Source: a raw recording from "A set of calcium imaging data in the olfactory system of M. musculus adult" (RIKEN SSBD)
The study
In vivo two-photon GCaMP imaging at several levels of the adult mouse olfactory system, comparing activity during nasal airflow (natural breathing, artificial sniffing or continuous flow) and during odors at several dilutions.

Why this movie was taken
It is one of many trials in a concentration series (butyric acid and 'Hex', hexanoic acid or hexanal) and serves as the blank; no odor is inferred from the file name. The mouse is tracheotomized, with artificial sniffing inferred at one cycle per 0.6 s. Mitral/tufted cells of the olfactory bulb (dendrites in glomeruli, inferred) carry GCaMP3, brighter when calcium rises. Both panels show the same 509 x 24 µm strip, 0.66 µm per pixel. Top: gray fluorescence, fixed contrast, lightly smoothed. Bottom: dF/F against the mean of 48-53 s, 4 µm blur: black no change, red +30%, yellow +80%, white +150% or more, blue -25%, cyan -50%. Frames are 0.106 s apart, each the mean of 3 scans, from 48.0 to 69.8 s of a 73 s recording. Stimulus times are not recorded; odor onset in companion trials is inferred at about 55 s. There is no motion or bleaching correction, and detector offset is not subtracted.

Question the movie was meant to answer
Without odor, does mitral/tufted calcium fluorescence change over the trial or with the sniff cycle, and if so where and when?

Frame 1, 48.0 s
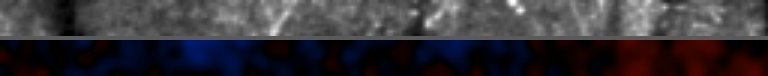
Mitral and tufted cells, the output neurons of the olfactory bulb, are resting close to their baseline calcium level, with different stretches of the strip deviating in opposite directions. Each of these cells typically sends its apical dendrite into one glomerulus, where axons of sensory neurons sharing one odorant receptor release glutamate onto it. Depolarization and spiking let calcium in, and GCaMP3 brightens, rising and decaying over hundreds of milliseconds and so blurring rhythms at 0.6 s per cycle. GCaMP3 shows a diffuse neuropil crossed by a few thin, bright processes, probably dendrites. The dark gaps are probably blood vessels, which lack the indicator and absorb light.

Because tracheotomy separates breathing from nasal airflow, the artificial sniff sets the rhythm at the nose. In other work, airflow alone can drive mechanosensitive sensory neurons, and local inhibition shapes the output. This blank asks how much of the bulb's activity needs no added odor.

Here the neuropil toward one end sits modestly above its 48–53 s mean, while broad central patches sit slightly below it. Regional differences in ongoing or sniff-driven input could produce this, but so could slight tissue movement; one frame cannot show sniff locking.

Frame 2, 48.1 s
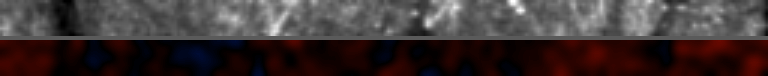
GCaMP3 fluorescence rises a little across most of the mitral/tufted neuropil within about 0.1 s. Much of the tissue that sat below its 48–53 s mean is now at or slightly above it, leaving only small central patches below. The end that was already raised stays modestly high, and the opposite end joins it.

A near-simultaneous rise in many dendrites would fit shared input. Airflow reaching the sensory epithelium could drive many receptor types together, and GCaMP3 can begin to brighten within this time. If so, this is probably the rising phase of one sniff response, with the lagging patches belonging to less responsive glomeruli or to more strongly inhibited cells.

Tissue movement is an alternative, but the tissue hardly slides sideways between these moments, by no more than about 0.1 µm, so only a shift in depth could matter. A fall and another rise about 0.6 s later would favor sniff locking, although a depth pulsation at that rhythm could mimic it.

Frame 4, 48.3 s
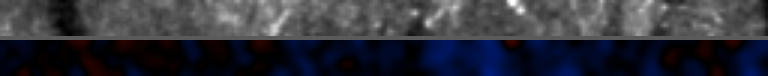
The mitral/tufted neuropil loses its brief calcium-signal rise within about 0.2 s, and most of it now sits slightly below its 48–53 s mean. The dip appears first in the central neuropil between the central bright process and the bright puncta. It then spreads to most of the strip and stays deepest there, about 5–8% below the mean, while scattered patches toward both ends remain near or just above it.

If this is sniff-driven, sensory input may be pausing and local inhibition curbing firing, letting the cells pump calcium out. The speed is compatible with the indicator: purified GCaMP3 at 37 °C releases calcium at about 5 per second, a half-time near 0.13 s (PMC4630588). Dropping below the mean needs no extra cause either, because that mean averages peaks and troughs rather than marking a resting floor.

The tissue barely moves sideways, so displacement along the strip is a poor explanation, though a depth shift remains possible. The earlier reading of a sniff response's rising phase still stands; recurrence near 48.7 s would show rhythm, not its cause.

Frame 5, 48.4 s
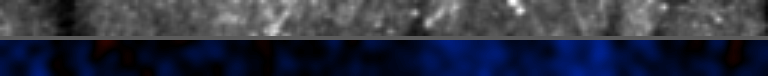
The mitral/tufted neuropil keeps sinking below its 48–53 s mean, and the dip now takes in nearly the whole strip. The central stretch, which fell first, barely deepens. The larger new drop, to roughly a tenth below the mean, is in neuropil beyond the bright puncta, next to a dark, probably vascular gap. Most of the slightly raised patches toward both ends fade, leaving only a few.

If activity is responsible, this is probably the trough between sniffs, with reduced receptor input and continuing calcium clearance letting GCaMP3 dim. The low falls about 0.3 s after the brief rise, near half a sniff cycle, but one swing cannot establish a rhythm.

The deepest new dip is unlikely to be the gap sliding over the neuropil, because the gap does not widen or encroach as the tissue dims. A neighboring bright process also dims while holding position. A calcium fall fits both, and a small focus shift cannot be ruled out.

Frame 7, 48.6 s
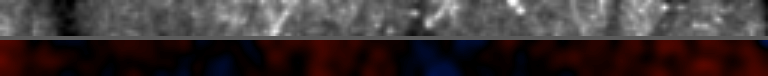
Mitral and tufted dendrites swing back from the trough, and within about 0.2 s GCaMP3 fluorescence climbs from below its 48–53 s mean to modestly above it over most of the strip. The recovery is staggered. Neuropil around the oblique process nearer the wide vascular gap starts early, both ends strengthen later, and a central patch beside the other bright process stays low.

The central tissue fell early and now recovers late, and it also lagged in the rise at 48.1 s. This return after roughly 0.5 s, with a similar layout, suits a 0.6 s rhythm. Airflow-driven sensory input could be starting again, with the central dendrites receiving weaker or later drive, or more inhibition. In other work, mitral and tufted cells lock to the sniff rhythm even without odor, each type at its own phase (PMC7378796).

Beyond the bright puncta the low is largely gone within 0.1 s. The neighboring gap stays about as wide as before, so a renewed rise in calcium is simpler than tissue sliding. One return still cannot separate sniff-driven calcium from a depth pulsation at the same rhythm.

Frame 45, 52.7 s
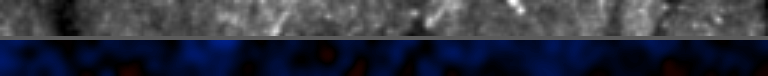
Mitral and tufted dendrites keep a regular rhythm before any inferred odor onset, repeating about every 0.6 s since 48 s, but territories do not brighten equally. In the latest cycle, GCaMP3 starts low at 52.0 s. From 52.1 s it rises beyond the dark gap beside the central bright process, peaks about 6–7% above the mean at 52.2–52.3 s, and is low again by 52.6–52.7 s. That spacing fits the inferred 0.6 s sniff. The neuropil between the two probable vessel gaps stays mostly slightly below its mean throughout this cycle.

That low is not lasting: the bounded patch before the oblique process pulsed about 10–15% above its mean at 50.0 and 50.5 s, and the oblique process brightened near 51.1 s. Individual glomeruli or dendrites therefore vary from sniff to sniff without odor.

The central patch that lagged earlier now leads, so its weaker drive or stronger inhibition is not a fixed property. The step at the gap could mark neighboring glomeruli receiving different input, with airflow-driven calcium mainly on one side. Uneven focus change could also contribute, although the bright processes hold position. There is no lasting rise.

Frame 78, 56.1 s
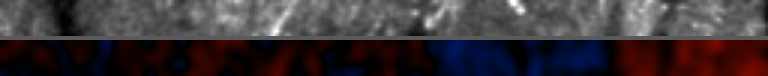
Mitral and tufted dendrites beyond the narrow dark gap, at the end opposite the wide vascular gap, switch on at about 55.2 s and now show a much stronger calcium signal than before. The first pulse lifts GCaMP3 from slightly below its mean at 55.0 s to about 20% above it at 55.3 s in the terminal neuropil, with the bright band beside the gap rising at the same time. The terminal neuropil stays about 10% above baseline at 55.5–55.6 s. A second pulse, led this time by the terminal neuropil, reaches about 30% in both at 55.8–55.9 s and falls to about 10% by 56.1 s. The rest of the strip rises more weakly, and the central neuropil ends slightly below its mean.

The size, the sharp border and the puncta brightening in place favor real calcium entry, probably in one or more strongly driven glomeruli. The fall between pulses is within reach of GCaMP3's decay.

The start comes soon after the inferred odor onset. In companion trials this same territory responds very strongly to butyric acid from about 55.0 s, so residual butyric acid is a good candidate. A valve-linked airflow change is another; chance timing is less likely.

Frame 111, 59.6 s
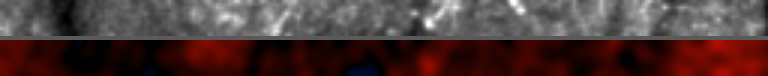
Mitral and tufted dendrites at the terminal end have kept pulsing with each sniff for about 4 s, and other territories now join them. Terminal pulses grew from about 20% above the mean at the start to about 34% by 57.6 s, and the troughs between them stay roughly 7–12% above it. In the latest cycle GCaMP3 climbs from that raised trough at 59.1 s to just over 30% at 59.4 s, about 40% in the brightest parts, and has halved by 59.6 s. The sharply bounded patch before the oblique process, which already pulsed to almost 20% near 58.4 s, and the tissue beyond the central bright process peak near 17% at 59.4–59.5 s, together with or slightly after the terminal end. The neuropil between them barely changes.

This patchwork probably reflects glomeruli with different receptor inputs, each pulse riding on calcium not fully cleared at the terminal end. The peak lies six 0.6 s cycles after the one near 55.85 s, with a pulse in every cycle between, which fits sniff locking. Persistence makes an isolated spontaneous event unlikely, leaving residual odor or altered airflow as candidates. The bright processes hold position, and the fall within each pulse is compatible with GCaMP3's own decay.

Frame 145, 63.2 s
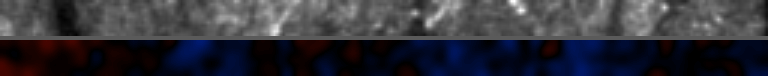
The terminal mitral and tufted dendrites have lost their strong calcium response. Their pulses shrank from just over 30% above the mean at 59.4 s to about 22% at 60.6 s. The last one, about 13% at 61.2 s, was followed by a return to baseline by about 61.5 s, so the activation lasted roughly 6 s. While it waned, neuropil beyond the central bright process pulsed to about 13–16% until 60.6 s, and tissue at the opposite end to about 10–15% until 61.2 s. Across the latest cycle, terminal GCaMP3 stays within about 5% of its 48–53 s mean. The bounded patch also loses its peak and is slightly below its mean even as most tissue recovers.

A weak rhythm survives. Neuropil from the central bright process to the narrow gap is lowest at 62.7–62.8 s, returns near its mean at 63.0–63.1 s and dips again by 63.2 s, about six sniff cycles after the 59.4 s peak. The tissue beyond the wide vascular gap peaks slightly later.

The extra drive has probably ended, since odor responses in companion trials also turn down at about 61.2–61.4 s. Receptor adaptation or local inhibition may explain the preceding decline.

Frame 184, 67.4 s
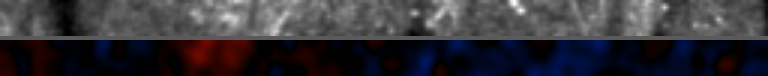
Mitral and tufted dendrites differ in their rhythm by territory, while the terminal end stays near its 48–53 s mean, so its strong temporary activation has not resumed. Between the central bright process and the narrow gap, GCaMP3 falls to about 10–15% below the mean at 66.9 s, is back near it by 67.2–67.3 s, then slips again. This low comes seven sniffs after the one at 62.7–62.8 s. Similar lows have recurred every cycle since about 65 s, while the peaks between them now only reach the mean.

The bounded patch before the oblique process still pulses in some sniffs. It reached about 14% above its mean at 64.9 s, skipped several cycles, then rose from slightly below the mean at 67.0 s to about 8% above it by 67.4 s, staying up as its neighbors fall. Its flat cycle near 63 s was therefore not a permanent loss.

Separate glomeruli probably follow the same airflow with different strength and timing. In the central tissue the baseline has slipped while the swing has not grown, so the lower troughs are not by themselves evidence of stronger inhibition. Reduced tonic drive could lower it, as could slow focus drift. Uniform bleaching is unlikely, since other territories stay near their mean.

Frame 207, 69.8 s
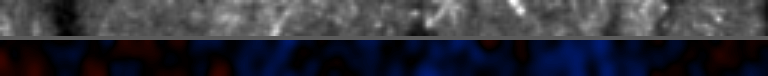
Mitral and tufted dendrites end the movie with a weak rhythm and no lasting calcium rise. Between the central bright process and the narrow gap, GCaMP3 bottoms out about 8–10% below its 48–53 s mean at 69.3–69.4 s, four sniff cycles after the 66.9 s trough. Most of that neuropil is back near its mean by 69.6 s, then sinks again by 69.8 s. Terminal dendrites recover first, peaking about 6% above their mean at 69.6–69.7 s. Small terminal pulses of about 8% also occurred near 67.8 and 68.4 s, all far short of the earlier activation. Tissue around the wide vascular gap follows at 69.7 s, late as in the cycle near 63 s.

The bounded patch before the oblique process pulsed faintly near 68.4 s but shows no clear pulse this time, so its response varies between sniffs, perhaps as sensory input and local inhibition shift in balance.

Regular spacing supports sniff locking, and staggered timing suits glomeruli with different input. A depth pulsation at the same rhythm cannot be excluded everywhere. However, in companion butyric acid trials the terminal rhythm nearly vanishes after the strong response while the central rhythm continues, which favors a neural origin at that end. The slightly low central baseline could be reduced drive, inhibition or drift.

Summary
Mitral and tufted cells receive receptor-neuron input in glomeruli, and airflow can drive that input even without odor. From 48.0 s to about 55 s, GCaMP3 stayed near its 48–53 s mean, with weak, patchy swings every 0.6 s, about 6% up or down at most sites that showed them clearly. The bounded patch gave two larger pulses near 50.0 and 50.5 s. The terminal end and the bright band beside it switched on at about 55.2 s. Eleven terminal pulses followed at sniff spacing, growing to about 34% above the mean by 57.6 s, weakening after about 59.5 s and ending after a last small one at 61.2 s. Terminal calcium stayed above baseline between pulses until then. The bounded patch pulsed to almost 20% near 58.4 s, and the tissue beyond the central bright process to about 17% near 59.4 s. The weak rhythm then continued, with central troughs about 8–14% below the mean on a slightly lowered baseline. Sensory drive, calcium clearance and probably local inhibition shape these signals. The percentages are minimum sizes, because detector offset dilutes them.

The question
Yes, fluorescence changes, with the sniff cycle and over the trial. A 0.6 s rhythm runs throughout, strongest at both ends and beyond the central bright process, and weak between the two bright processes. The tissue moves sideways by less than 0.1 µm at that rhythm. In companion butyric acid trials the terminal rhythm nearly disappears after a strong response while the central one continues, so at least the terminal rhythm is mostly neural. Sniff locking itself rests on spacing, because no airflow trace is available, and depth pulsation may add to it elsewhere. The clear trial-linked change is at the terminal end, from about 55.2 to 61.4 s, close to the odor period of companion trials. Its cause is open: residual odor, a solvent or a valve-linked airflow change. No rise outlasts the response.

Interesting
First, the terminal end responds for about 6 s in a nominal blank while the neuropil between the two bright processes barely changes. This territory is also the one that butyric acid drives most strongly in companion trials, so traces of butyric acid are the leading candidate. It also responds weakly in the 'Hex' trials, which a shared contaminant, a valve effect or weak odor sensitivity could explain. I am confident of the response, less so of the cause. Clean-air, solvent-only and valve-disconnected trials, with flow recorded, would separate these.

Second, terminal pulses grow over the first few sniffs, then weaken before the stop. This could be calcium or indicator accumulation followed by receptor adaptation or inhibition, or simply changing stimulus strength. I am confident of the pattern. Faster indicators, imaging of receptor axons and a photoionization detector would test the explanation.

Third, territories differ from sniff to sniff: the bounded patch pulses near 50.5, 58.4, 64.9 and 67.4 s but not near 63 or 69.6 s. Central troughs look deeper late, but the baseline slipped while the swing shrank slightly, so stronger inhibition is not needed. My confidence in inhibition is low. An activity-independent second fluorophore, and local blockade of GABA receptors, would help.

